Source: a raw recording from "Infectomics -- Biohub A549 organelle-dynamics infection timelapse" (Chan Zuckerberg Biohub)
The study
Live A549 human lung adenocarcinoma cells carrying fluorescent reporters are imaged in 3D over time on Mantis, a combined label-free and light-sheet microscope, in three conditions: uninfected, dengue virus (MOI 5) and Zika virus (MOI 5), with 81 fields per condition in one well each.

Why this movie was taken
It is one field of the uninfected control (well B2; no virus or vehicle added), part of a collection for comparing cell and organelle dynamics with and without infection; it was not chosen for what it shows. Left panel: fluorescence, green = CAAX-mScarlet (plasma membrane), magenta = H2B-IFP (nucleus). Right panel: label-free phase of the same field, one plane. No channel reports infection. 11 frames, 120 min apart, from 5 h to 25 h after the other wells were infected (taking the archive's hours post perturbation as the first frame). 0.260 µm per pixel. Fluorescence is a projection that may not span the cells' whole depth, shown with gamma 0.7 and fixed contrast; the brightest parts can saturate. Bleaching, drift and focus are not corrected. Fields of one well can overlap, so they are not independent replicates.

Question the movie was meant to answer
How do the shape, arrangement, number and nuclei of uninfected cells behave over these 20 h, as a reference for the infected wells?

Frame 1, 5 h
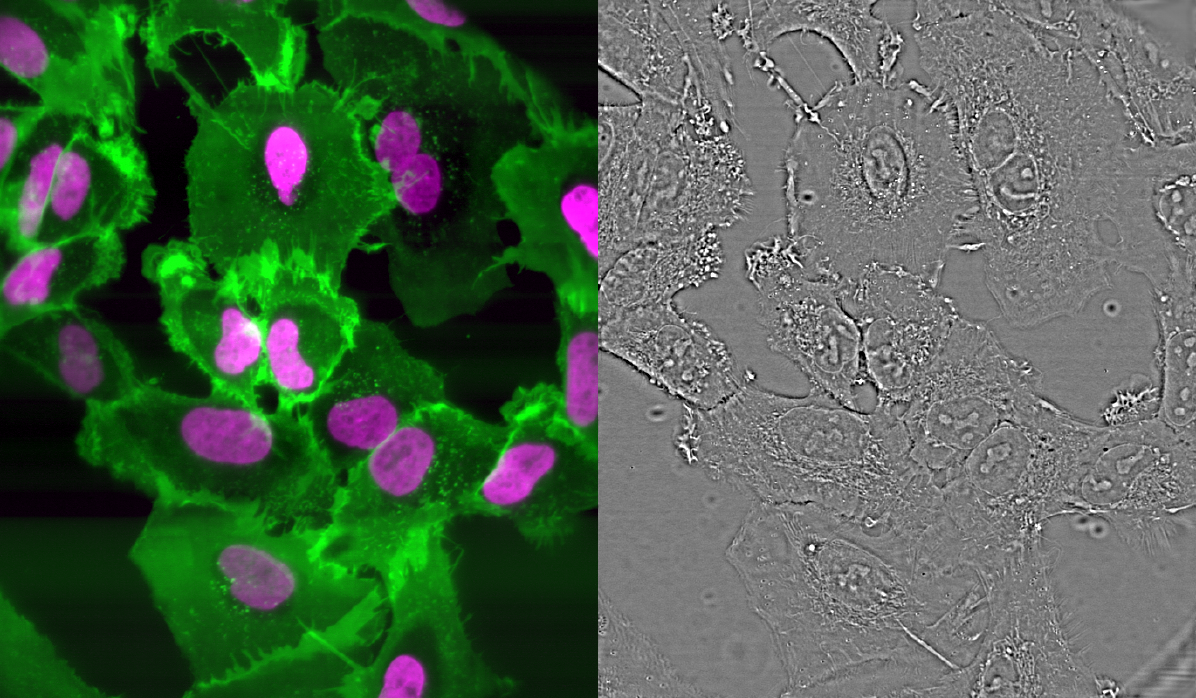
These A549 cells are an epithelial line from a lung adenocarcinoma that grows as flat, migratory cells, dividing roughly once a day in typical culture and filling open substrate until crowding slows them. CAAX-mScarlet is held in the plasma membrane by a lipid anchor, so it brightens where membrane folds or overlaps. H2B-IFP sits in nucleosomes and reports chromatin shape and compaction. With no virus added, the field can show how much movement, division and nuclear distortion these cells produce by themselves.

At 5 h the cells form a loose, subconfluent sheet, well spread and touching in places, with bare substrate between groups. Many are exploring their borders, with CAAX-rich ruffles and fine spikes at free edges and contacts. CAAX puncta around several nuclei are probably endosomal membrane. All clearly visible nuclei look interphase, with smooth chromatin and, in phase, nucleoli; none shows condensed chromosomes. Two small neighbours with indented nuclei share a bright contact, so they may be recent sisters, though their division was not seen. Two nuclei pressed together in one broad, dim cell suggest binucleation, but overlapping cells remain possible. A tapered, H2B-bright nucleus in a well-spread cell shows that odd nuclear shape occurs without infection; its brightness may only reflect reporter expression.

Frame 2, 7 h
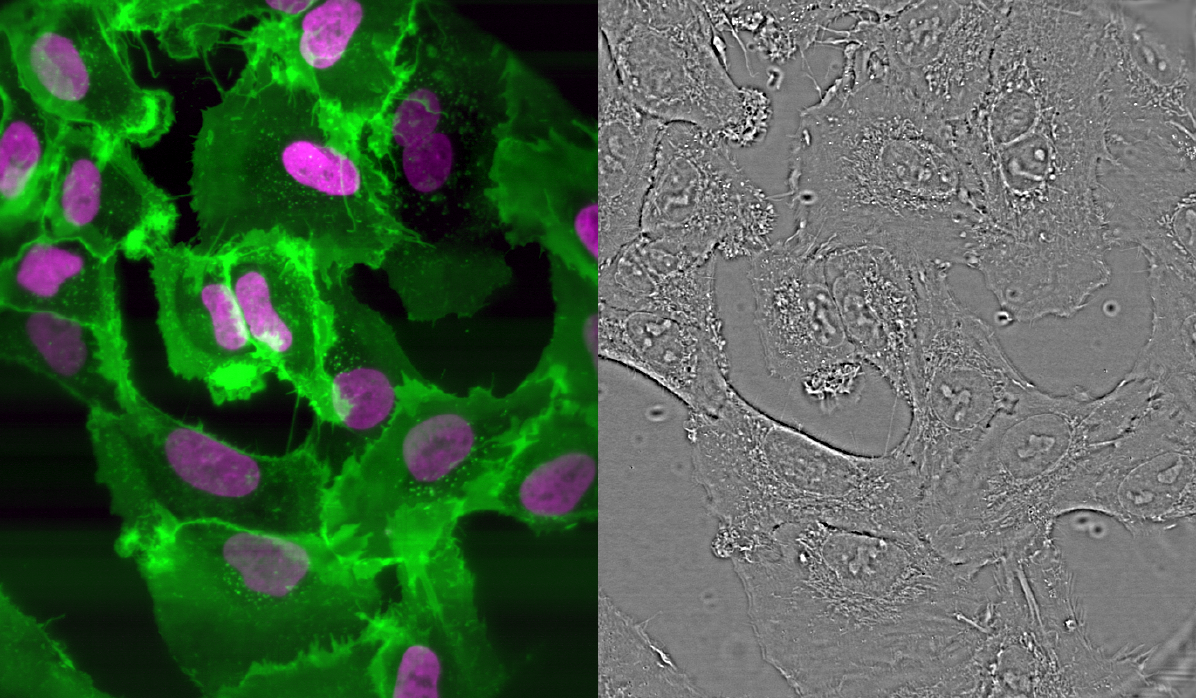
Over these two hours the cells rearrange by crawling and remodelling their contacts, not by dividing: no nucleus shows condensed chromosomes, although a brief mitosis could fit between frames. The small central pair has let go of the cell below it, and bare substrate has opened between them. That cell's new border is a smooth concave arc, as expected where contractile actin pulls an edge between remaining anchor points, and thin CAAX strands in the gap are probably retraction fibres or tethers. The pair's large ruffle has moved from its outer upper corner to the side facing the gap, so protrusion is being redirected.

The pair stays joined, its nuclei now elongated and parallel along their contact. The tapered nucleus has become a smooth oval and shifted toward one side of its cell, so that distortion was reversible and probably mechanical. The two nuclei in the broad, dim cell remain pressed together, strengthening the case for binucleation, whereas other close nuclei have separated with their cells.

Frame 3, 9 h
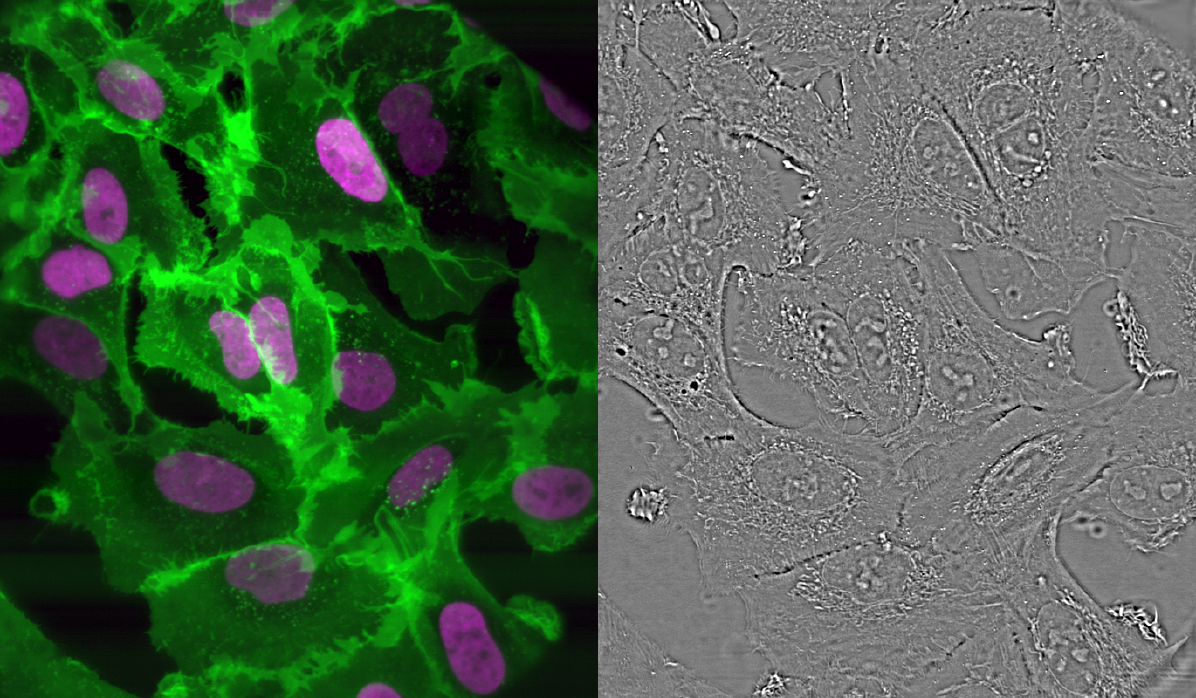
The sheet is closing its gaps by spreading and crawling: again no nucleus shows condensed chromosomes, and I see no clear division. The joined pair has advanced on the side where its ruffle had faced the gap, and now meets the cell below through a broad, CAAX-rich overlap, so the earlier detachment was temporary. Actin-driven protrusion probably led this advance, followed by new adhesion. The opening above has also narrowed to a slit as the cells on both sides extended toward each other, and the cell right of the pair has pushed a lamella into neighbouring bare substrate.

Nuclei follow their cells. The H2B-bright nucleus has turned to lie along the border with the putative binucleate cell, while a formerly broad oval nucleus below and right of the pair has narrowed as its cell elongated. Its chromatin remains interphase-like, so mechanical squeezing or stretching is likelier than mitosis or death. The two nuclei in the dim cell still travel together, which further favours binucleation.

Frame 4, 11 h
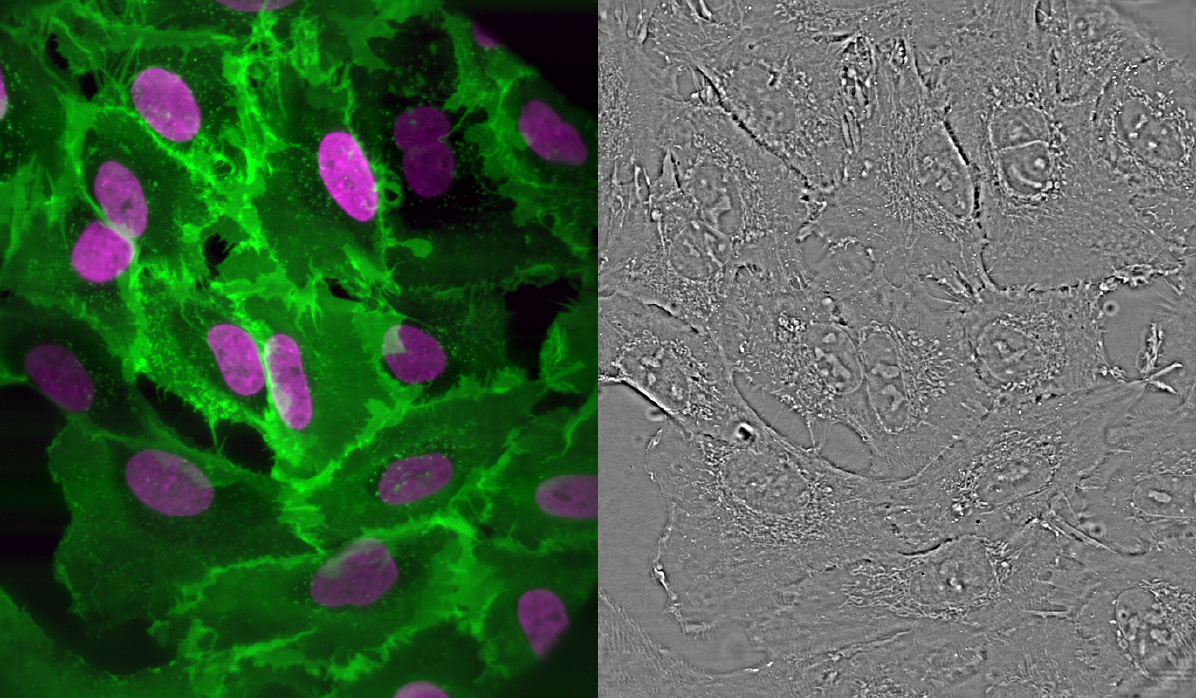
The sheet keeps tightening by cell spreading and sliding, and again no nucleus shows condensed chromosomes. The right member of the joined pair has flattened into a broad lamella that now overlaps its right-hand neighbour: a sharp-edged patch of CAAX lies across part of that cell's nucleus. The neighbour's nucleus has shifted about 15 µm away, and much of the opening above it has closed. Protrusion has probably spent the pair's folded membrane, since their large ruffles have shrunk. Their nuclei are smoother and have slid along the contact, as expected if the cells can shear past each other while staying attached.

Below, a large nucleus has moved about 22 µm with its cell, while the nucleus narrowed at 9 h has widened only slightly and stays elongated, so any recovery of its shape is slow or partial. Two nuclei on the left, separate at 9 h, now touch at a CAAX-rich border, so proximity alone does not prove binucleation. The putative binucleate cell remains the better case: its nuclei have stayed paired throughout, with no CAAX border running fully between them.

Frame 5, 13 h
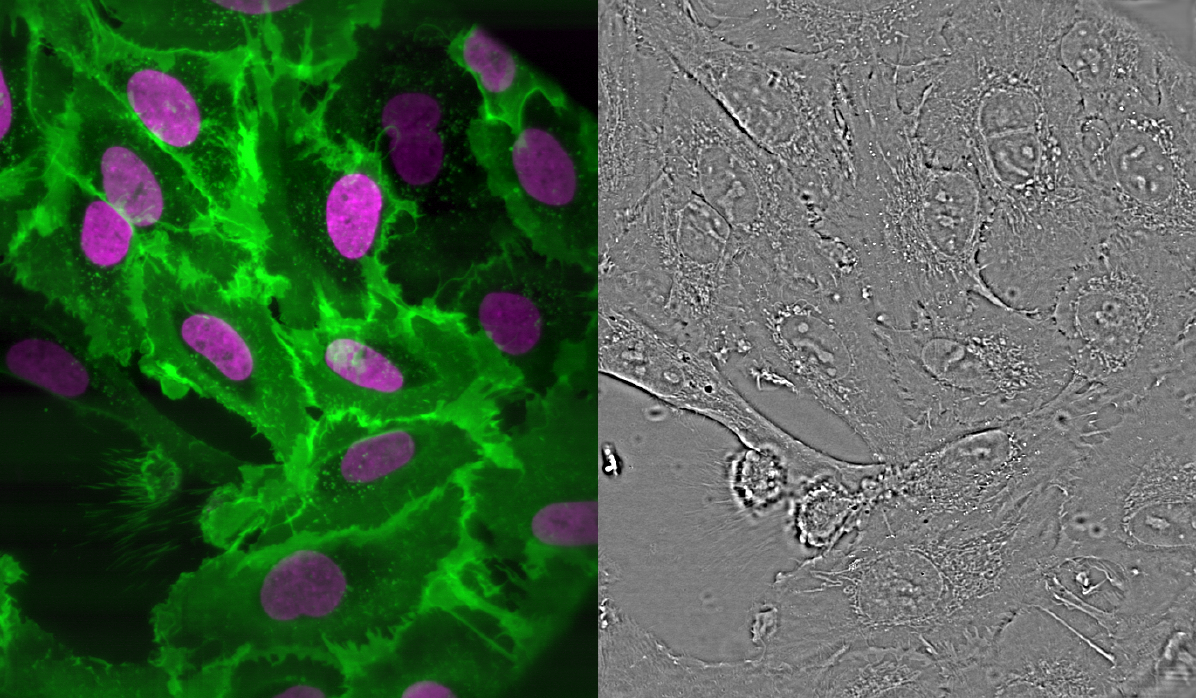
The broad cell below the former pair has given up its spread shape and is dividing. Its flat lamella and oval interphase nucleus are gone, and two similar, compact, rounded bodies stand at the edge of the newly bare substrate. CAAX-rich threads radiate from around one of them, like the retraction fibres that keep rounded mitotic cells attached to the substrate (PMC7614879). Each body holds one faint H2B patch, and the two patches lie about 12 µm apart, so the chromosomes have probably separated already and this is telophase or cytokinesis. The faintness suggests that most of the chromatin lies above the projected depth. One patch per equal body makes death with fragmentation less likely, and respreading would be the test. A dim neighbour now borders the opening with a long, smoothly curved process, probably under tension.

The joined pair has stayed in contact while its nuclei moved apart, from about 15 to 38 µm. The right nucleus made most of that shift, about 20 µm, leaving a narrow CAAX-rich border and small gaps between the cells. The putative binucleate cell's nuclei remain pressed together.

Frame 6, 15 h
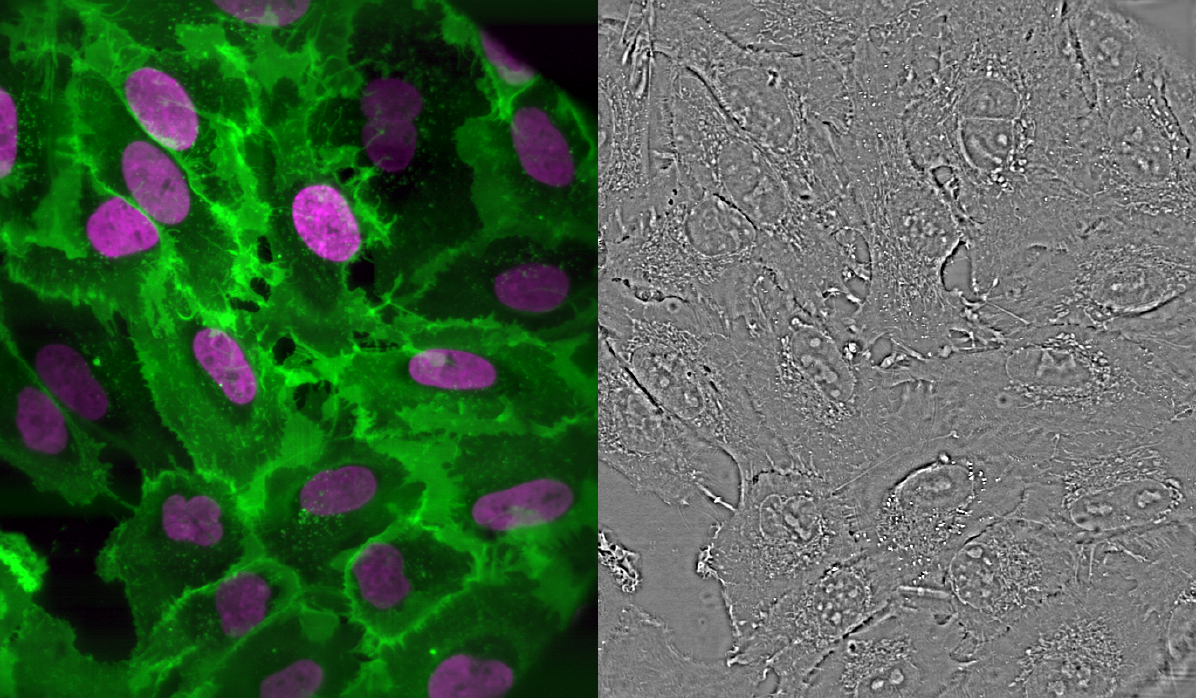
The respreading test is passed: the cell that rounded below the former pair has divided. Its rounded bodies are gone, and a flat cell with a deeply lobed nucleus stands at the edge of the opening. A straight, beaded bridge, bright in phase, joins it to a newly spread cell beside the dim neighbour. The bead is probably the midbody, so these are the likely sisters, their nuclei already about 47 µm apart. Together they carry about as much H2B as the oval nucleus present at 11 h.

A second cell has probably gone through all of mitosis between frames. The large oval nucleus just below has been replaced by two smaller, lobed nuclei with matching texture, about 37 µm apart on either side of its former place, and their combined H2B equals what it held at 13 h. Phase shows nucleoli in all these nuclei, as expected when chromatin decondenses after mitosis. A compact CAAX-bright fold at the far side of the opening contains no H2B and lies on a spread cell's edge, so it is more likely a ruffle than a dying cell.

The left member of the former pair has spread a broad lamella over much of the bare wedge. The right nucleus has moved another 23 µm away, and holes now perforate the stretched, CAAX-rich contacts between them, probably where adhesion is yielding to tension. The H2B-bright nucleus looks coarser, possibly early condensation. The putative binucleate cell's nuclei remain paired.

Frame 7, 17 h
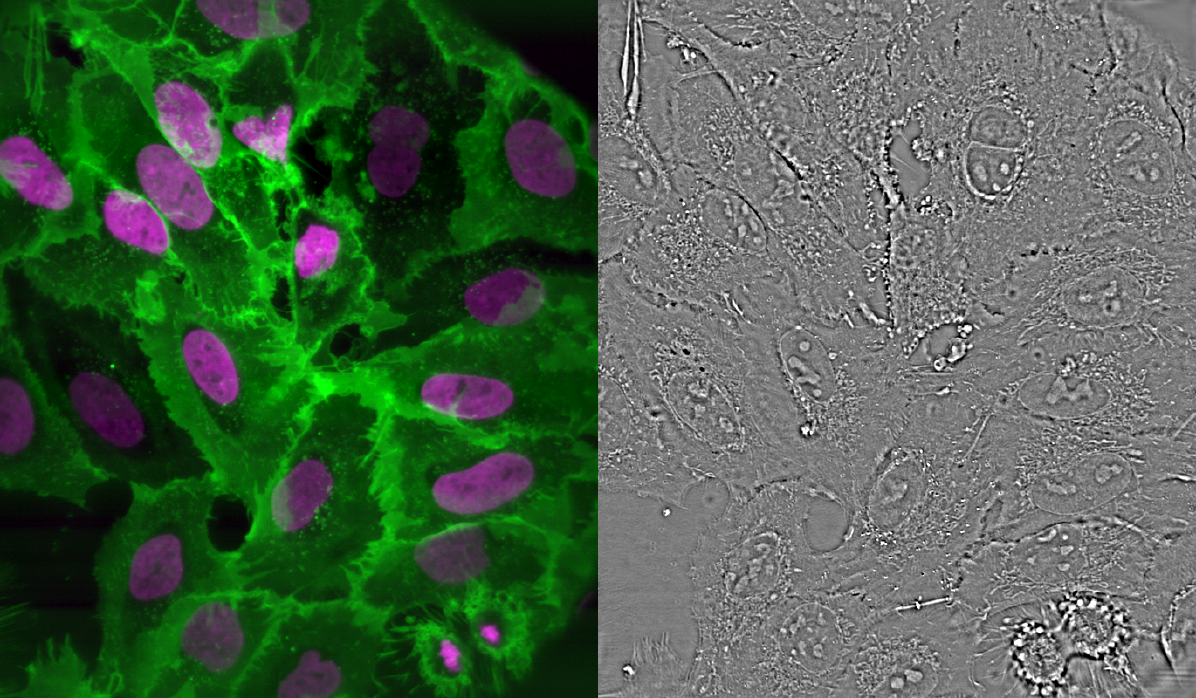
Two more cells have gone through mitosis, one of them caught in the act. At the lower right, one cell is in late anaphase or telophase: two small, dense H2B masses lie about 12 µm apart in two rounded bodies that are still close together, with CAAX-rich spikes holding them to the substrate. The large interphase nucleus seen there at 15 h is probably its parent.

The H2B-bright nucleus has been replaced by two small, equally bright, irregular nuclei on either side of a long, straight border. They are probably its daughters, since they hold nearly equal H2B and together almost all of the parent's. Its coarse chromatin at 15 h was therefore probably prophase, and mitosis and early respreading fitted within two hours.

The lobed nuclei from the two divisions below have become smoother and larger, as expected in early G1 when nuclei re-expand. The beaded bridge is no longer visible, so those sisters have probably completed abscission, though the bridge could simply have thinned from view. Neighbouring lamellae have reduced much of the wedge to a smooth, round gap. The putative binucleate cell has not split.

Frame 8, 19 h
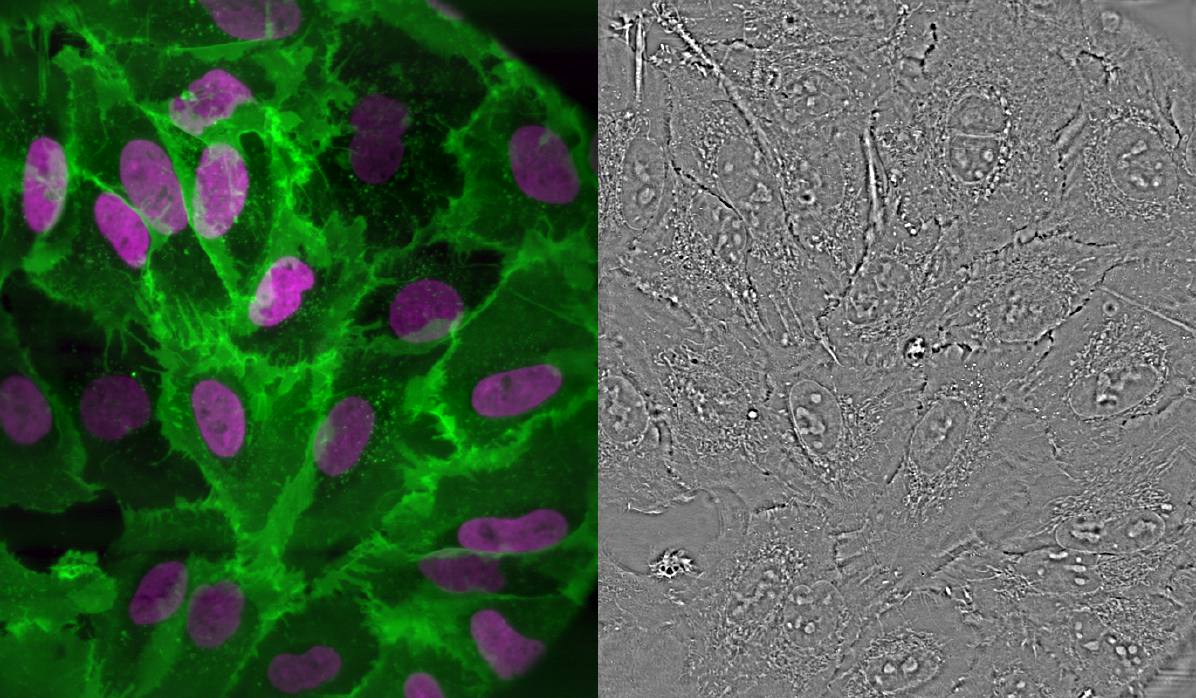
The lower-right division has finished: the telophase pair is gone, and a wedge-shaped nucleus and another at the field's lower edge, both with open chromatin, are the likeliest daughters. Two hours sufficed for decondensation, nuclear growth and respreading. The brighter daughters from the other division have probably enlarged and smoothed too, one still notched, but nuclei crossed above and one daughter's identity is uncertain. No nucleus is now condensed.

The sheet has sealed most of its internal holes. The round gap and the perforated contacts have become broad, CAAX-rich overlaps, so local detachment is reversible. Protrusion probably closed them, although a contractile rim could have helped. The two nuclei above the gap moved about 13 and 19 µm in opposite directions, showing that cells still slide within a nearly closed sheet. A ruffling lamella now enters the remaining bare area from the lower left. The dim cell's nucleus on the left has become nearly circular without growing, and its chromatin looks slightly coarser, which could mean approaching mitosis or only relaxed stretch. The putative binucleate pair has moved together again.

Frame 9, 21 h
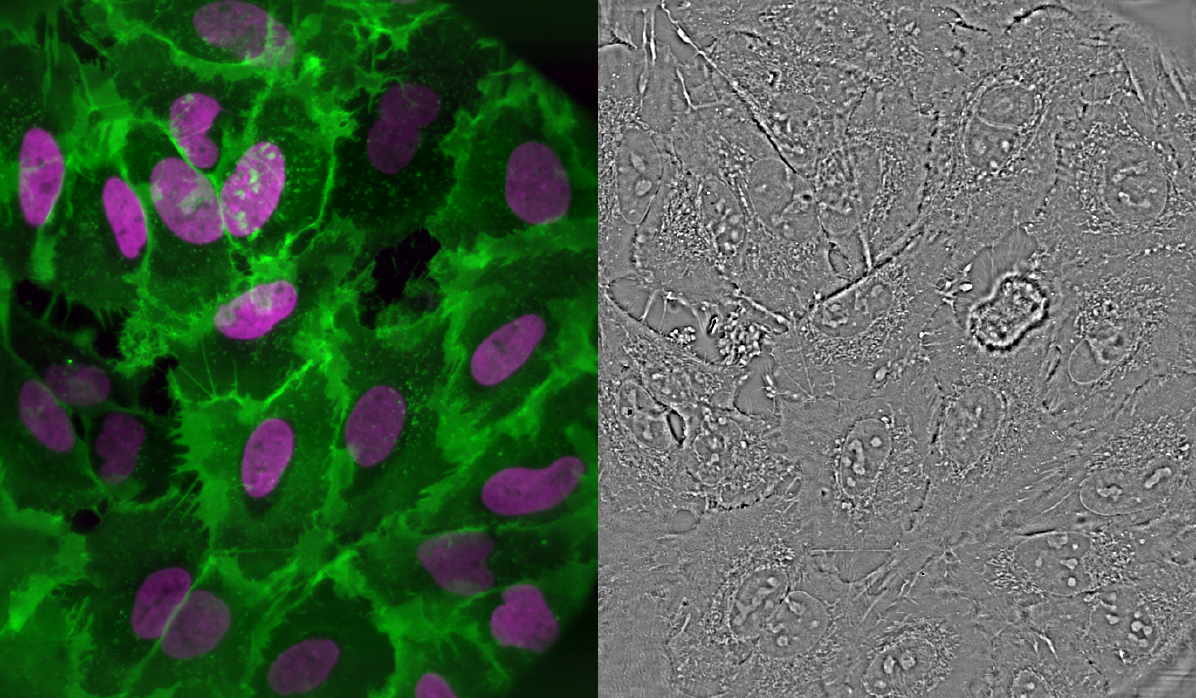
Two more cells appear to have entered or completed division. Right of centre, the cell whose oval nucleus lay below the binucleate candidate has given up its spread shape. In its place, phase shows a compact, refractile, slightly waisted body, with bare substrate and CAAX-rich spikes around it. Only two faint H2B patches remain there, about 11 µm apart, one toward each end. With the waist, they fit anaphase or early cytokinesis, most of the chromatin having probably risen above the projected depth. Death is less likely but not excluded until it respreads.

On the left, two small nuclei with similarly dim H2B have replaced the dim cell's single nucleus, and both are already decondensed. Together they carry about as much H2B as that nucleus did, so they are probably its daughters, and its rounding at 19 h probably preceded mitosis.

The lower-left bare area has largely closed, while smaller gaps have opened near the dim nuclei, so cells are still exchanging contacts. The brighter of the earlier daughter nuclei is smoother and longer, consistent with G1 recovery. The putative binucleate pair persists.

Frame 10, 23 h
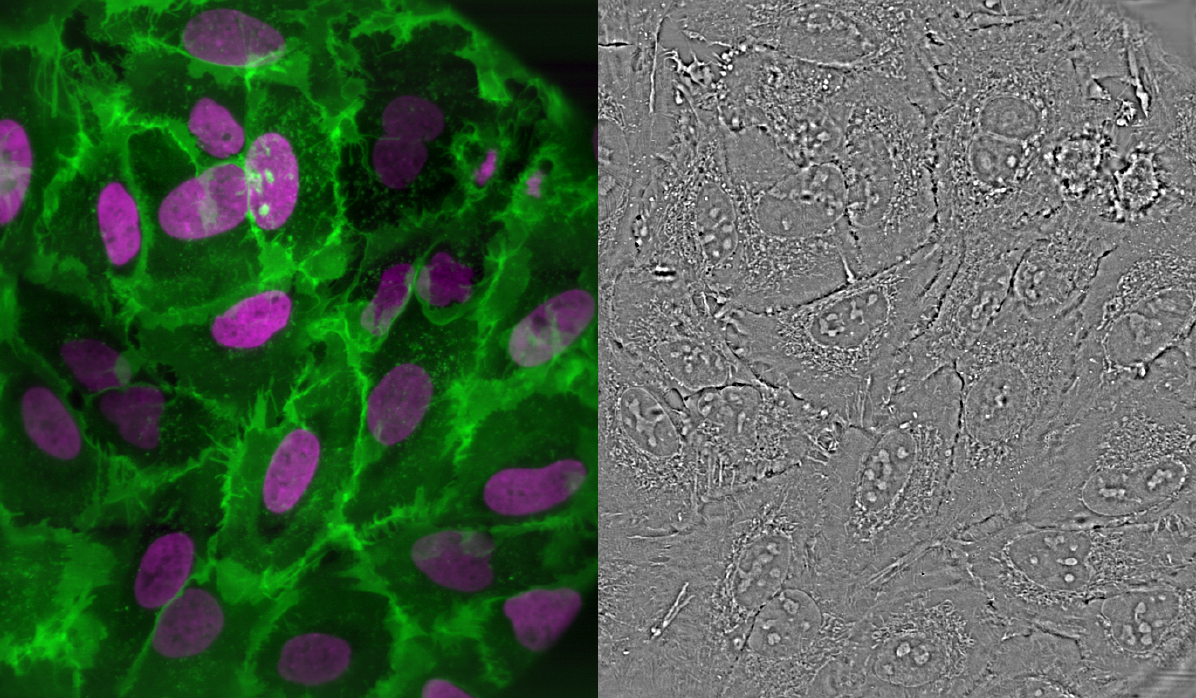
The respreading test is passed: the compact body right of centre was a dividing cell. Two small nuclei with interphase-like chromatin, one irregular and one deeply lobed, now lie on either side of a CAAX-rich border, with combined H2B close to that of the single nucleus at 19 h. Their cells have spread over the gap the rounded parent left, so death is now unlikely. The lobes are typical of nuclei re-forming after mitosis.

Another division is finishing near the upper-right edge. The large oval nucleus there has been replaced by two small H2B masses about 13 µm apart, and phase shows two rounded, refractile bodies. Telophase or cytokinesis fits best, with entry and chromosome separation inside two hours. The masses show only about a third of the former nucleus's H2B, probably because part of the chromatin lies above the projected depth, so respreading is again the test.

The dim sisters on the left remain close as the gaps beside them shrink, while the notched nucleus above has smoothed. The neighbouring putative binucleate pair persists.

